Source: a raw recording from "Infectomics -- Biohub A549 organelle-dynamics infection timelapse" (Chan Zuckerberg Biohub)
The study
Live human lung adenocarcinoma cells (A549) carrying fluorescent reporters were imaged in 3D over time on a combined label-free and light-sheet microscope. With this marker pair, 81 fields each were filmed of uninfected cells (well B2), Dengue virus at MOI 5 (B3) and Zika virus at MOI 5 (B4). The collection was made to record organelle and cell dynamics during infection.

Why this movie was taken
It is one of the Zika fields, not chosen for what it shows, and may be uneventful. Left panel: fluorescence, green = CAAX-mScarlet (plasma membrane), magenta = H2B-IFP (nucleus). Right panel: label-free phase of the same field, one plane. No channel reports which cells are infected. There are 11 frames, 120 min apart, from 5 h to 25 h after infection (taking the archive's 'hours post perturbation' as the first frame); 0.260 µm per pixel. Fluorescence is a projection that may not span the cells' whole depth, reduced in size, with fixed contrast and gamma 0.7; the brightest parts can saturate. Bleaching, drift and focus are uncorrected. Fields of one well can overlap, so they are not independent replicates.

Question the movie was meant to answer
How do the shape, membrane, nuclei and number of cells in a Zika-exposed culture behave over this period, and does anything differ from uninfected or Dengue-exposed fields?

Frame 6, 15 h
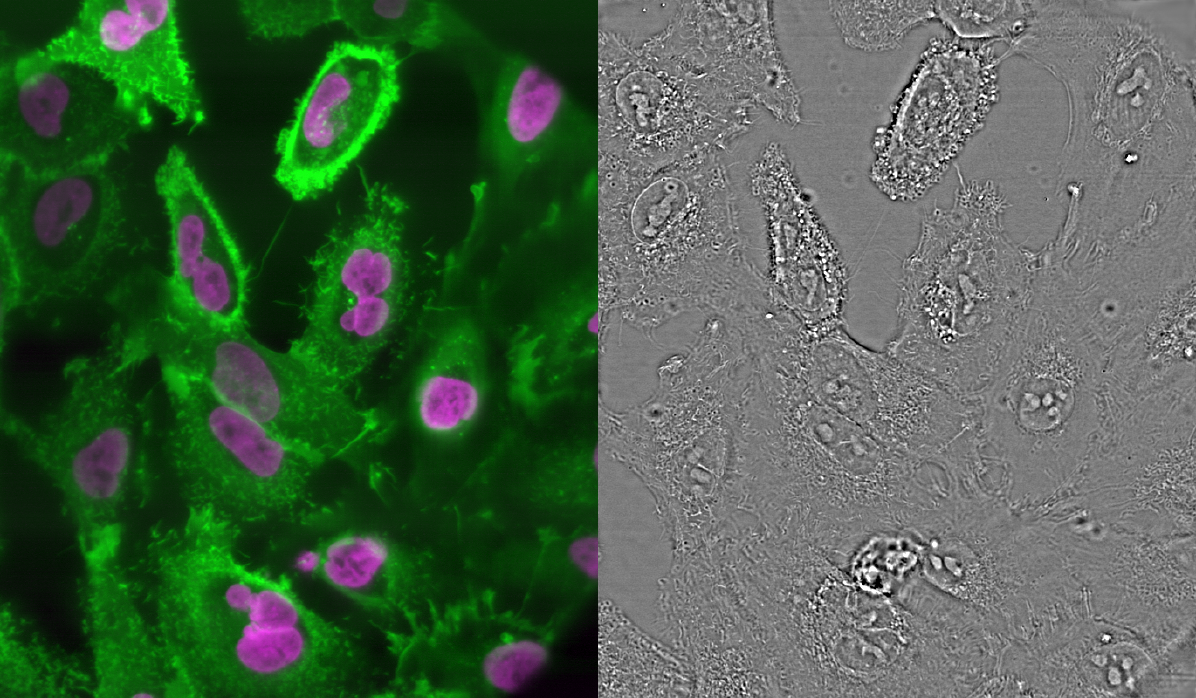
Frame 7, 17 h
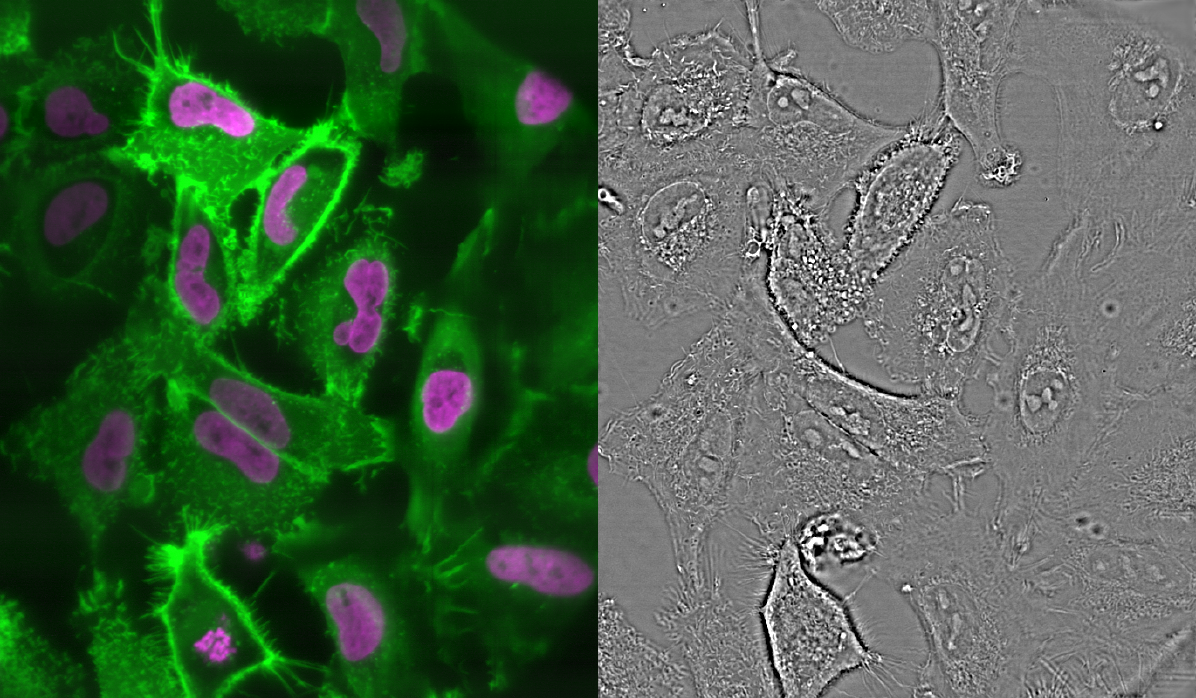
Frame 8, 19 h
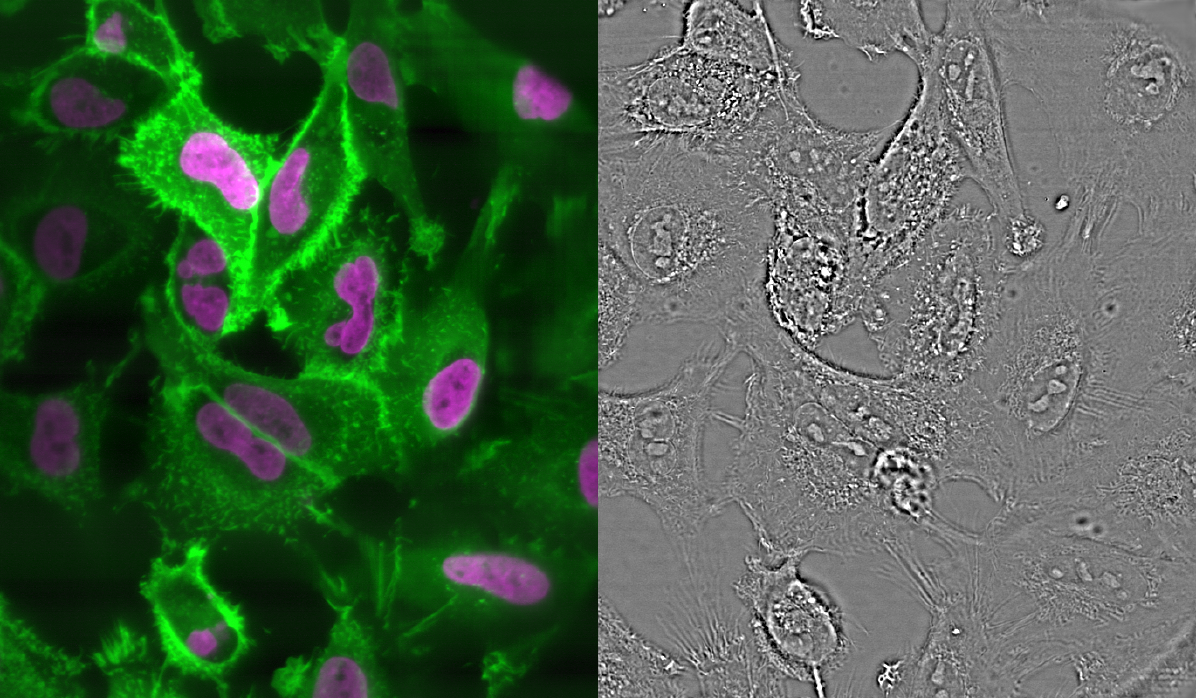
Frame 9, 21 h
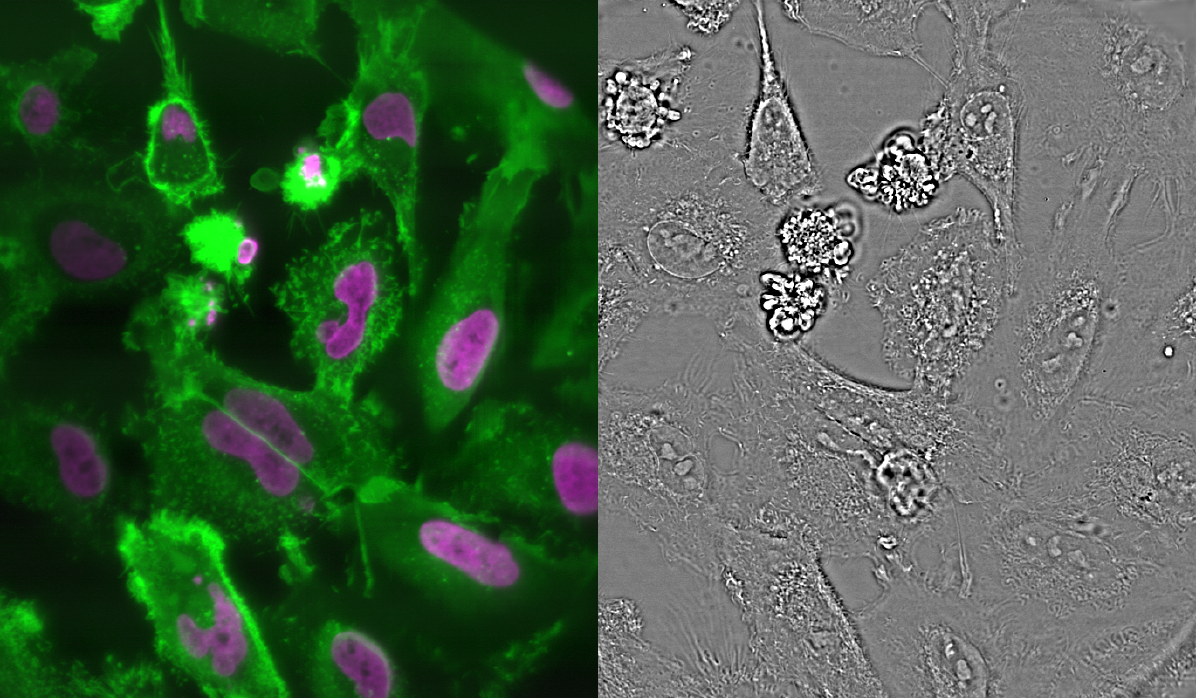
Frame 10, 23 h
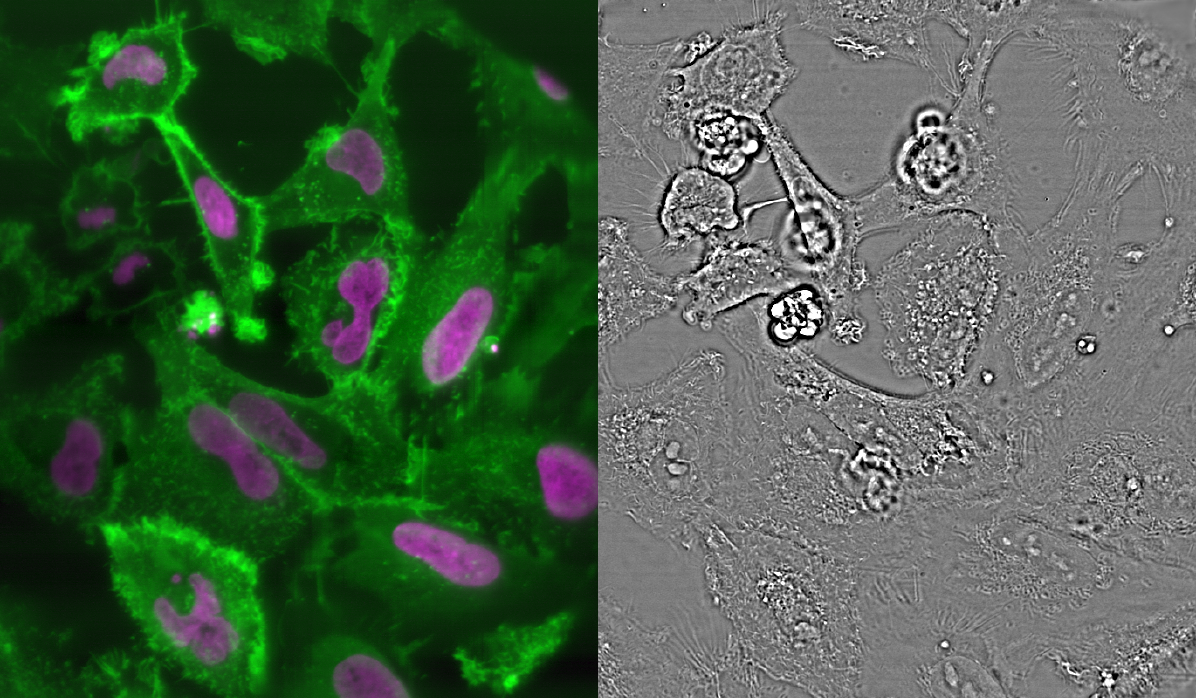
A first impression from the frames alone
Three membrane-bright cells gather into tight contact and then die within the same two-hour interval. Frames: at 17–19 h these three cells, among the most CAAX-dense in the field, tighten their mutual contacts. At 21 h all three are blebbed bodies with collapsed H2B, while the adjacent multilobed and paired cells stay attached. Knowledge: shared infection, contact-borne death signals or light damage in high reporter expressors can each cluster deaths. Inference: contact plus a shared contracted, CAAX-dense state may define the group at risk. Deaths of flatter, dimmer cells by 25 h argue against reporter load as the only cause.

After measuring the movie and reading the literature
Three touching cells die together, with a fourth
In one Zika-exposed field, three touching, brightly labelled lung cells and one dim cell beside them all became blebbing bodies between two frames taken two hours apart, while three other cells abutting the group survived; a single cluster cannot show whether contact or brightness mattered.

What cannot be tested comes first. Nothing here marks infection, caspase activity or light dose, frames are 2 h apart, and there is one cluster, found by looking. Cause is untested.

The event is real. At 19 h three cells, with a bilobed, a bright and a kidney-shaped nucleus, lie in contact and are the brightest of 17 in CAAX. At 21 h all three are replaced by blebbed bodies with collapsed or fragmented H2B; both the fluorescence and the phase panel show it, and neighbours are continuous. A projection shows contact in plan view only, and thickness can inflate CAAX.

The account needs narrowing. A fourth, CAAX-dim cell abutting the trio became a blebbed body in the same interval (death inferred from phase). So 4 of 17 cells died: 3 of 3 in the trio, 1 of 4 abutting cells and 0 of 10 others. Only the bright-nucleus cell moved in; the other two were neighbours from 5 h, with nuclei farther apart at 19 h (33.5 µm) than at 5-13 h, and were already bright at 5 h. The bright rounded lower-left cell survived, as did three abutting cells to 25 h. A dim neighbour appears to have divided. Neither contact nor brightness defines who died.

Several measurements go against calling it chance. The trio is tight and bright (0.15% of triples each). Death was 4/7 in the contact group against 0/10 outside (p 0.015); cells dead by 25 h had higher CAAX than survivors (p 0.049). Leaving the cluster out of the hazard, three or more deaths have probability 0.14 and four or more 0.037; including it gave 0.34 and 0.14. All are post hoc. With the trio set aside, abutting cells show no significant excess (1/4 against 0/10, p 0.29).

Elsewhere, no touching cluster was found in 5 other movies, though deaths there are few and some frames were not viewed. Blebbed bodies appear in 3 of 3 Zika fields and the Dengue field, and not late in two uninfected ones. One well per condition limits any claim about the virus.

I favour ordinary late death of separately infected cells, at about 60%, with shared local timing next at 20% and a contact-borne signal at 10%. The nearest paper, PMC5850402, followed Zika-infected A549 cells live: infected cells died, unmarked neighbours mostly did not, and its authors argue for cell-autonomous death. What remains new is one unproven cluster. Cohort death by signals is known in other tissues (PMC3779319). The record reports nothing on death.

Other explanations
1. Shared local timing without a death signal (neighbours infected together, or common lineage or local state): about 20%. For: packing. The bilobed and kidney cells were neighbours from 5 h. Against: no shared division seen; the bright-nucleus cell arrives from the upper left at about 15 h. Infection unmarked.
2. Contact-borne or local death signal (TNF/TRAIL, apoptosis-induced apoptosis): about 10%. For: 4/7 against 0/10 (post hoc); the one extra death abuts the trio. Against: once the trio is set aside, abutting cells died 1/4 against 0/10 (p 0.29); top, right-hand and multilobed cells still have intact nuclei at 25 h (tracks across 2 h gaps); order unresolved. A dim cell beside the group appears to divide at 23 h, with two dim flat cells at 25 h (inferred).
3. A CAAX-dense contracted state marks risk: about 5%. For: the p values above. Against: the dim fourth death; the bright rounded lower-left cell (fourth highest) survives and respreads; two cells bright from 5 h; ring and disc intensity is confounded by thickness and rounding.
4. Light damage in high expressors: about 4%. For: the dying trio is brightest in CAAX. Against: uninfected fields with very bright nuclei show no such late deaths, and dim cells die. No unilluminated control.
5. Display or splice artefact: about 1%.

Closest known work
PMC5850402 (nearest; opened at passages): same - A549, Zika, live imaging (MOI 10), death judged by label-free morphology; infected cells die, unmarked neighbours mostly do not, and the authors argue for cell-autonomous death. Differs - has an infection reporter; the passages read give no test of spatial or contact clustering. Left as new: only one post hoc cluster of near-simultaneous deaths, unproven as more than chance.
PMC7349056 (opened at passages): same - Zika-infected A549 with shrinkage and blebbing; differs - RIG-I knockouts, low MOI, days; wild-type cells largely protected.
PMC3779319 (opened at passages): apoptosis-induced apoptosis and cohort death through TNF/JNK in fly discs and mouse hair follicles; precedent for rival 2, not virus or A549.
PMC7697661 (abstract opening only): TRAIL-mediated apoptosis in Zika-infected neural progenitors.
PMC8835863 (abstract opening only): review of apoptosis in Zika infection.

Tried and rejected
NOT RUN, needed: clustering test over all fields against position-shuffled controls; infection marker; caspase reporter; finer time steps; unilluminated wells. Data not available here.
RUN in this field only: compactness and CAAX permutation, contact-group Fisher tests, leave-cluster-out hazard, CAAX in dead against alive.
Blebbed-body detector (phase variance): finds the 21 h bodies but merges touching ones and picks up vacuolated living cells and debris; coarse trend only. Lower threshold rejected as too permissive. Segmentation merged touching nuclei, so hand-placed centres were used.
ARTEFACT: projection can hide depth, so contact is seen only in plan view, and rounding or thickness raises projected CAAX; saturation clips the 21 h bodies (not used for ranking). Clipping, sampling and scaling cannot by themselves make three spread cells into blebbed bodies, as the separately acquired phase panel shows the same change and neighbours are continuous. The 2 h sampling can create apparent simultaneity. Choosing this field and trio can create apparent clustering. The drift and saturation printout of a check was cut off and is not used.

